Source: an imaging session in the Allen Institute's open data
# When the mouse rests, its visual cortex is busiest just before the picture appears

A mouse watched the same striped pattern flash on and off for 27 minutes. While it ran, its visual cortex became active when the stripes appeared and quietened when they left. When it stopped, the order slowly reversed. Within about half a minute the cortex was surging at the end of each blank pause, just ahead of the next flash, and was only half as active late in the flash itself.

The surge looks like anticipation, but its timing suggests a rebound from the previous flash. The session holds a second look-alike: nearly a quarter of the neurons grow steadily more active when a flash fails to come, yet they start before anything is missing. Much of what this circuit does happens in the pauses, and it depends more on the animal's state and on what it has recently seen than on whether a stimulus is on time.

## The circuit and the experiment

Primary visual cortex (V1) receives the eye's signals through the thalamus and exchanges them with its neighbour, the lateromedial area (LM). Predictive theories hold that such areas learn what should happen next and signal departures from it. The simpler alternative is that each stimulus disturbs the circuit, which then recovers at its own pace. A steady rhythm makes the two look alike, so this experiment, part of the Allen Institute's OpenScope project, breaks the rhythm.

The mouse, a five-month-old male, was head-fixed on a disc and had no task. It ran for 60% of the 73-minute session. Its neurons, excitatory and inhibitory alike, carried the calcium indicator jGCaMP8s, confined to their cell bodies. Two-photon imaging followed 742 cells in V1 and 744 in LM about 11 times a second, at four depths per area from 55 to 395 µm, roughly layer 1 to layer 4 or upper layer 5. Activity is given as percentage change in fluorescence (ΔF/F). Cells began responding to their preferred stimulus within about 0.1 s, a delay that, like those below, includes about 0.03 s of screen lag.

In the regular block, one drifting grating appeared 2,239 times for 0.37 s, separated by 0.33 s of grey. Occasionally the gap was 0.13, 0.48 or 1 s, or a grating was omitted, 35 times each. Mixed blocks before and after kept the rhythm but shuffled 14 directions of motion. A later irregular block showed the repeated grating with unpredictable gaps of 0.13 to 1.5 s, plus omissions. All measurements below come from this one session.

## At rest, most of the cortex rebounds after each grating

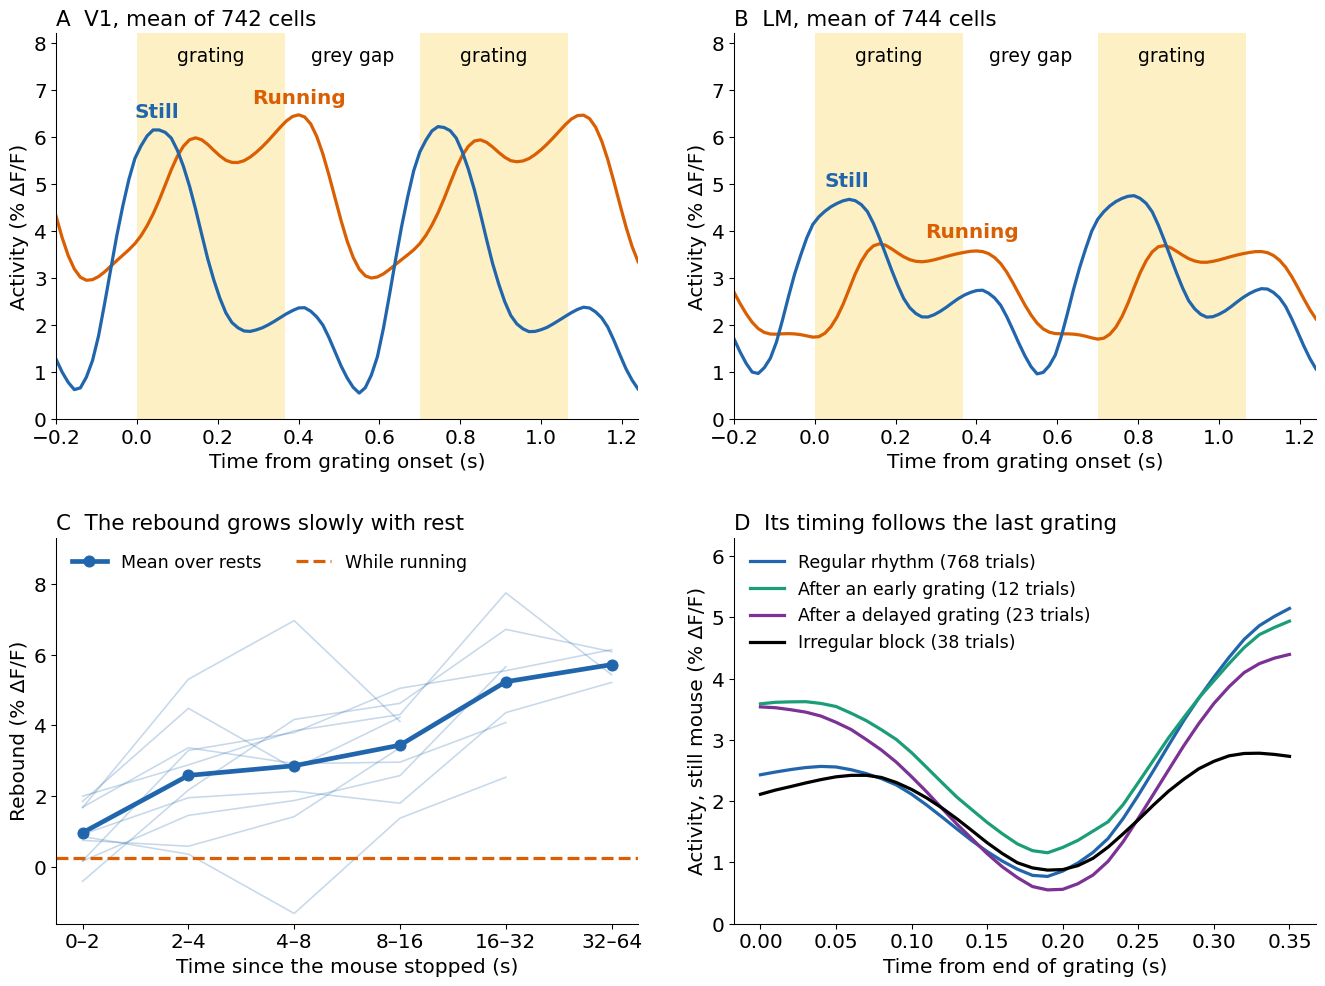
In the running mouse, the average cell stood at 4.7% ΔF/F late in the grating and 2.7% at the end of the gap. In the still mouse the values were 2.4% and 4.9% (panels A and B). The resting cortex fell to a trough 0.19 s after the grating ended and then shot upward. Its estimated spiking peaked just before the next grating appeared, and the slower fluorescence crested just after. This rebound, the rise from the trough to the end of the gap, measured 4.3% ΔF/F at rest and 0.3% during running.

Most cells joined in. At rest 85% rose reliably, between 76% and 90% in every imaged plane. Glow from surrounding fibres cannot account for this, since 61% still rose with that signal subtracted in full. Running cortex split instead, with 29% of cells rising and 26% falling over the same interval. At rest, V1 and LM rebounded strongly or weakly together from one gap to the next (correlation 0.74).

The rebound kept time with the preceding grating (panel D). It reached half height 0.28 s after an ordinary grating ended, 0.28 s after an early one and 0.27 s after a delayed one. In the irregular block, where the next onset could not be known, it came at 0.26 s, although it was only about half as large, partly because rests there were shorter. Its arrival just as the next grating is due is therefore probably a coincidence between the circuit's recovery time and the chosen gap. As these gratings all lasted equally long, either their start or their end could be the trigger.

Other work has described a 3–5 Hz rhythm in mouse visual cortex that visual stimuli can trigger, that reduces responsiveness (Einstein and colleagues, 2017) and that is tied to the loop between thalamus and cortex (Nestvogel and McCormick, 2022). A silence followed by a shared surge after 0.3 s would fit one cycle of that rhythm, although fluorescence stayed high when the next grating was withheld. This is an inference, since the thalamus was not recorded and the imaging was too slow to resolve the rhythm well.

## The resting state takes many seconds to arrive

The cortex did not switch when the legs stopped (panel C). In the regular block the rebound was 1.0% ΔF/F in the first two seconds of a rest, 2.9% after 4–8 s and 5.2% after 16–32 s. It grew in all ten rests that lasted over 15 s, with a time constant near 11 s (plausible range 7–35 s). It left much faster, averaging 1.1% in the first two seconds of renewed running. Such a slow approach suggests fading arousal, perhaps falling acetylcholine or noradrenaline, more than the loss of a movement signal. No pupil measurement was available to check this.

Running did not forbid the rebound. In the mixed blocks the running cortex still produced one of 1.7% ΔF/F, against 3.2% at rest, and it grew less as a rest went on, so the stimulus matters too. Nor was the resting cortex blind. Cells driven by the repeated grating reached about half their running level, yet in the mixed blocks the population still identified which of 14 directions was shown on 94% of resting trials, against over 99% of running trials.

The longest rest, five and a half minutes, revealed a further state. After about two minutes, both areas began to swell and fade together every five or six seconds. The average correlation between cells at these slow rates rose from 0.05 to 0.13, and the rebound shrank a little, from 5.4% to about 4.6% ΔF/F. LM led V1 by 0.08–0.15 s, much as it did in other rests. The mouse may have been growing drowsy. If so, the rebound may be strongest at intermediate arousal, but that rests on one episode.

## Nearly a quarter of the cells climb through an empty gap

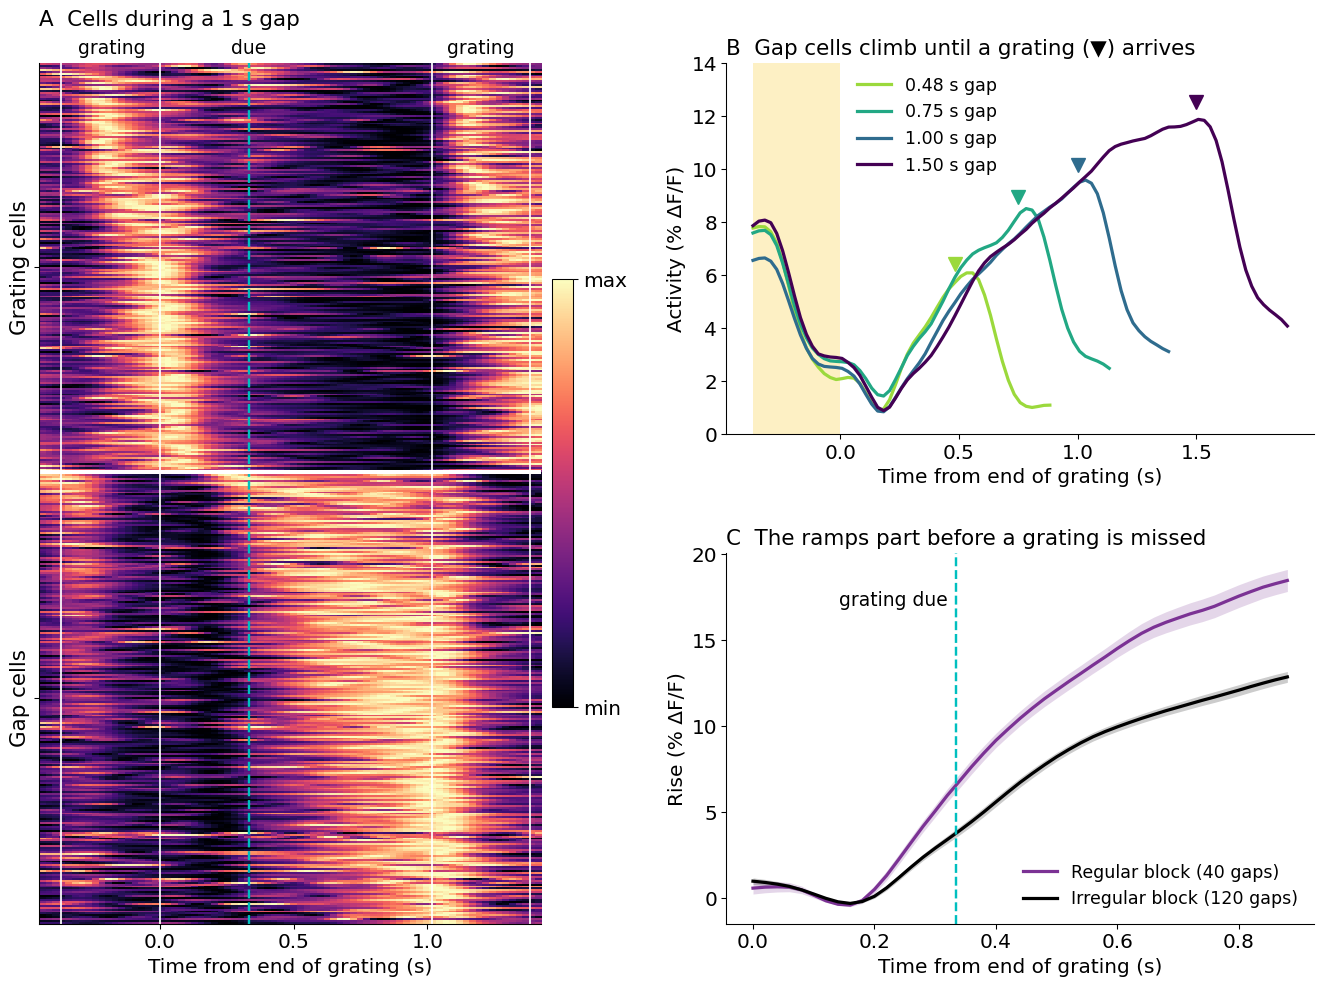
Gaps of a second exposed two populations of almost equal size in the regular block. Grating cells, 350 of them (24%), were more active late in the grating than late in the gap. Gap cells, 341 (23%), did the opposite. Randomly shifted stimulus times yielded at most one such cell, and 97% of grating cells and 83% of gap cells kept their preference in the irregular block. Panel A shows cells chosen and ordered on half the long gaps and displayed on the other half.

Gap cells began to rise about 0.2 s after a grating ended, in running as well as rest. They passed the moment when the next grating was due without a jump, and fell only when one actually arrived. Given the longer gaps of the irregular block they kept climbing, from 8.9% ΔF/F at about 0.9 s to 11.5% at about 1.4 s (panel B). The ordinary rhythm thus cuts off a slow ramp near its start, and an omission lets it continue.

Cells differed in pace. The median gap cell reached half height at 0.49 s, and the middle 80% did so between 0.31 and 0.73 s, in a moderately repeatable order (rank correlation 0.48 between sets of trials). They accumulated instead of taking turns: 74% peaked after 0.8 s, though firing probably levels off sooner than fluorescence. The population therefore carried elapsed time. A readout fitted to the irregular block tracked time within gaps of the regular block with a correlation of 0.91, although it ran somewhat ahead.

State changed which cells climbed most. The pattern of ramp sizes across gap cells repeated well within running or within rest (correlations 0.85–0.91) but much less between them (0.36–0.51).

The likely mechanism is release from inhibition recruited by the large grating. Gap cells were not simply non-visual, since 60% were sensitive to the position of small patches. Interneurons expressing the peptide VIP are known to be suppressed by high contrast (Millman and colleagues, 2020) and to ramp between familiar images (Garrett and colleagues, 2020). They are too rare to make up 23% of neurons, so many gap cells are probably excitatory. Electrical recordings have likewise found ramps that run uninterrupted through omissions (Nitzan and Buzsáki, 2025).

## The ramp is steeper in the regular block, even before anything is missing

One result does resemble a surprise signal. During running, the most reliable gap cells rose by 16.6% ΔF/F when a long gap was a rare event in the regular block, and by 11.5% when it was commonplace in the irregular block (panel C). That is 44% more, on trials not used to choose the cells, and it held at matched running speeds. The advantage ranges from about 20% to 80% depending on which block is used to pick the cells.

However, the advantage was already there before a grating could be missed. By the end of an ordinary gap these cells had risen by 5.7% ΔF/F in the regular block and 4.0% in the irregular one, which is 43% more, and in the long gaps of panel C the early lead was larger still. The ramp was steeper from its start, with no visible step at the violation. Rhythm alone did not guarantee a steep ramp either. The mixed blocks had the same beat and rare omissions, though mostly other directions of motion, and gave only 11.4% and 13.9%.

The cause is open. Grey filled 49% of the regular block and 69% of the irregular one, so gap cells may adapt when grey is plentiful. Against quick fatigue, their ramps were no smaller after a long preceding gap than after a short one, and did not shrink over the first gaps of the irregular block. A general expectation that a stimulus will come soon is also possible, as is slow change over the session, because the irregular block came later. A related study found nearly identical responses to odd intervals in fixed and jittered contexts (Huang and colleagues, 2026). This mouse agrees on the lack of a timed error signal but shows a difference in gain.

## A mistimed grating is treated much like any other

A grating that arrived 0.2 s early during running drew a reliably larger response than usual from only 5 of 1,486 cells. As a group, grating cells were about 15% brighter than usual, against 8% in the irregular block, but their signal from the previous grating had not yet faded. No cell showed a detectably greater effect of earliness in the regular block than in the irregular one. A grating 0.15 s late enhanced none. These tests rest on 20 and 13 running trials, so small effects could have escaped.

After a full second of grey, grating cells came within about 5% of their usual fluorescence. Their estimated spiking was 13% higher, but long gaps gave a similar benefit in the irregular block, as expected of recovery from adaptation. The mouse did not detectably change speed after early or missing gratings.

The odd effect came one beat later. The next grating, which was back on schedule, drove these cells 11% less than usual (standard error 3%), after allowing for running speed. The irregular block hinted at a weaker dip of 4% (standard error 2%), so the effect may not need a broken rhythm. One guess is that the ramp leaves behind inhibition lasting about a second.

## Running favours deep V1, and the surface favours grey under steady repetition

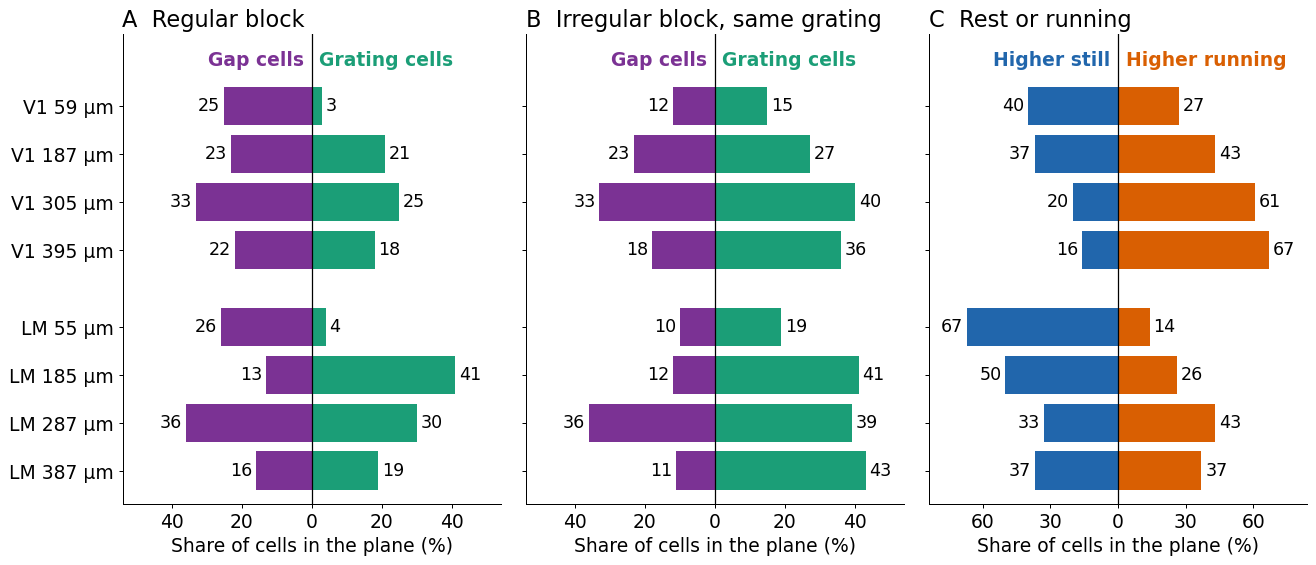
In the regular block, the cells near the surface, at 55–59 µm, were seldom driven by the grating. Gap cells outnumbered grating cells there by 46 to 6 among 180 neurons (panel A). Deeper down the two were balanced, 295 to 344. Dim signals do not explain this, because the brightest superficial cells split 12 to 2. The opposite extreme lay just 130 µm lower in LM, where 41% were grating cells and 13% gap cells.

This taste for grey was not a fixed property of the surface. With the same grating in the irregular block, superficial grating cells outnumbered gap cells 30 to 20, much as they did deeper down (panel B). In the mixed blocks they led by 41 to 18. Running alone does not explain the reversal, since on running trials gap cells led 29 to 8 in the regular block and trailed 12 to 35 in the irregular one. One guess is that superficial cells adapt especially strongly to fast, prolonged repetition.

Running also sorted cells by depth (panel C). Overall it raised activity in 41% and lowered it in 36%. In V1, the share it raised grew steadily from 27% near the surface to 67% at 395 µm. LM leaned toward rest in its upper planes, where running suppressed 67% of the most superficial cells and 50% of those at 185 µm. Of the cells affected, 87% changed in the same direction in later blocks. Their brief fluctuations also grew or shrank with their mean level, which argues against a mere shift of focus as the animal moved.

Layer 1 is known to contain almost exclusively inhibitory neurons, which act on the upper dendrites of deeper cells, where feedback arrives. If the superficial cells here are of that kind, inhibition of those dendrites shifts into the pauses during steady repetition and, particularly in LM, eases during running. Their identity is inferred from depth alone, and these planes may graze layer 2.

## Two thousand repetitions leave no lasting loss

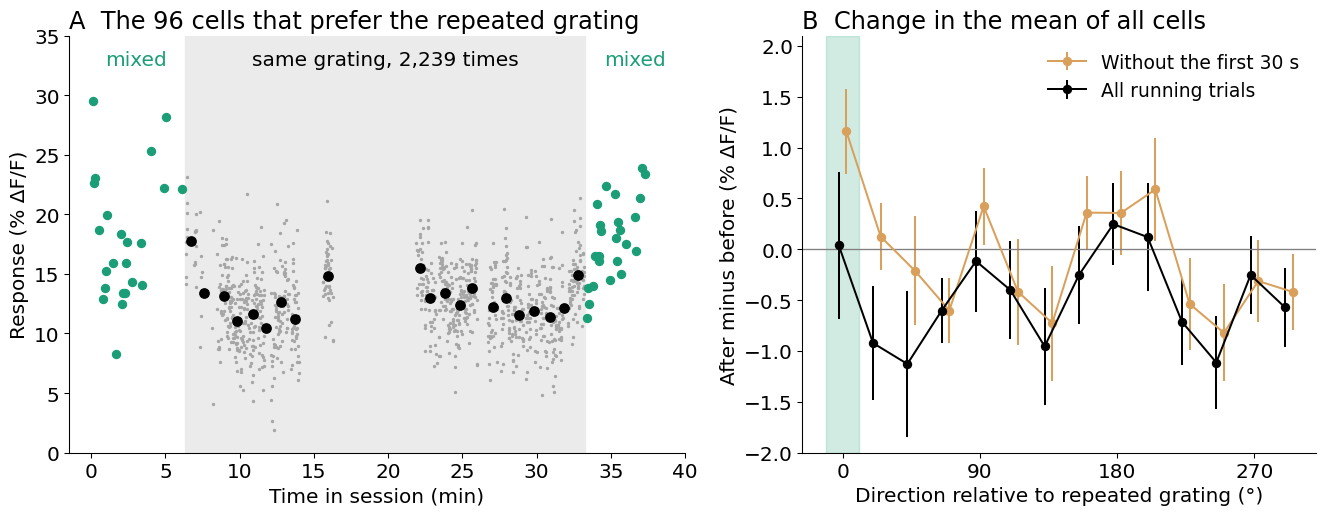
The 96 cells that preferred the repeated direction responded at 18.0% ΔF/F when it appeared among others and 13.2% when it appeared alone, a loss of 27% (panel A, running trials only; black dots are one-minute means). The loss was in place within the first few minutes and did not deepen over the next twenty. When variety returned, they stayed at 13.2% for the four showings in the first 35 s, reached 17.7% over the next 75 s and then 19.6%. Cells preferring other directions showed no such climb. This fits ordinary stimulus-specific adaptation with recovery over a minute or two.

Across all cells, the repeated grating lost no ground either (panel B, with standard errors). Mean activity during it was 4.4% ΔF/F both before and after the regular block, over 20 matched pairs of running trials, while dissimilar directions slipped from 5.0% to 4.4%. The difference between those two changes is within chance.

Days of viewing one stimulus while running are known to enhance V1 responses to it, but this half hour gives only a hint of that. In the opening 30 s of the session the cortex was nearly twice as active as usual. Without that period the repeated direction does show a gain, from 3.5% to 4.7%, but the result turns on leaving out three trials.

## What this cortex does with time

In this mouse, each grating left two processes in its wake. One was a fast, widely shared dip and rebound that grew as the animal settled. The other was a slow climb in about a quarter of the cells, which carried the time since the last stimulus and whose steepness varied with the block. Both produce activity just before a regular stimulus, and neither needs knowledge of when that stimulus will come. Downstream circuits could use such signals to form predictions, but V1 and LM gave little sign of flagging a broken one.

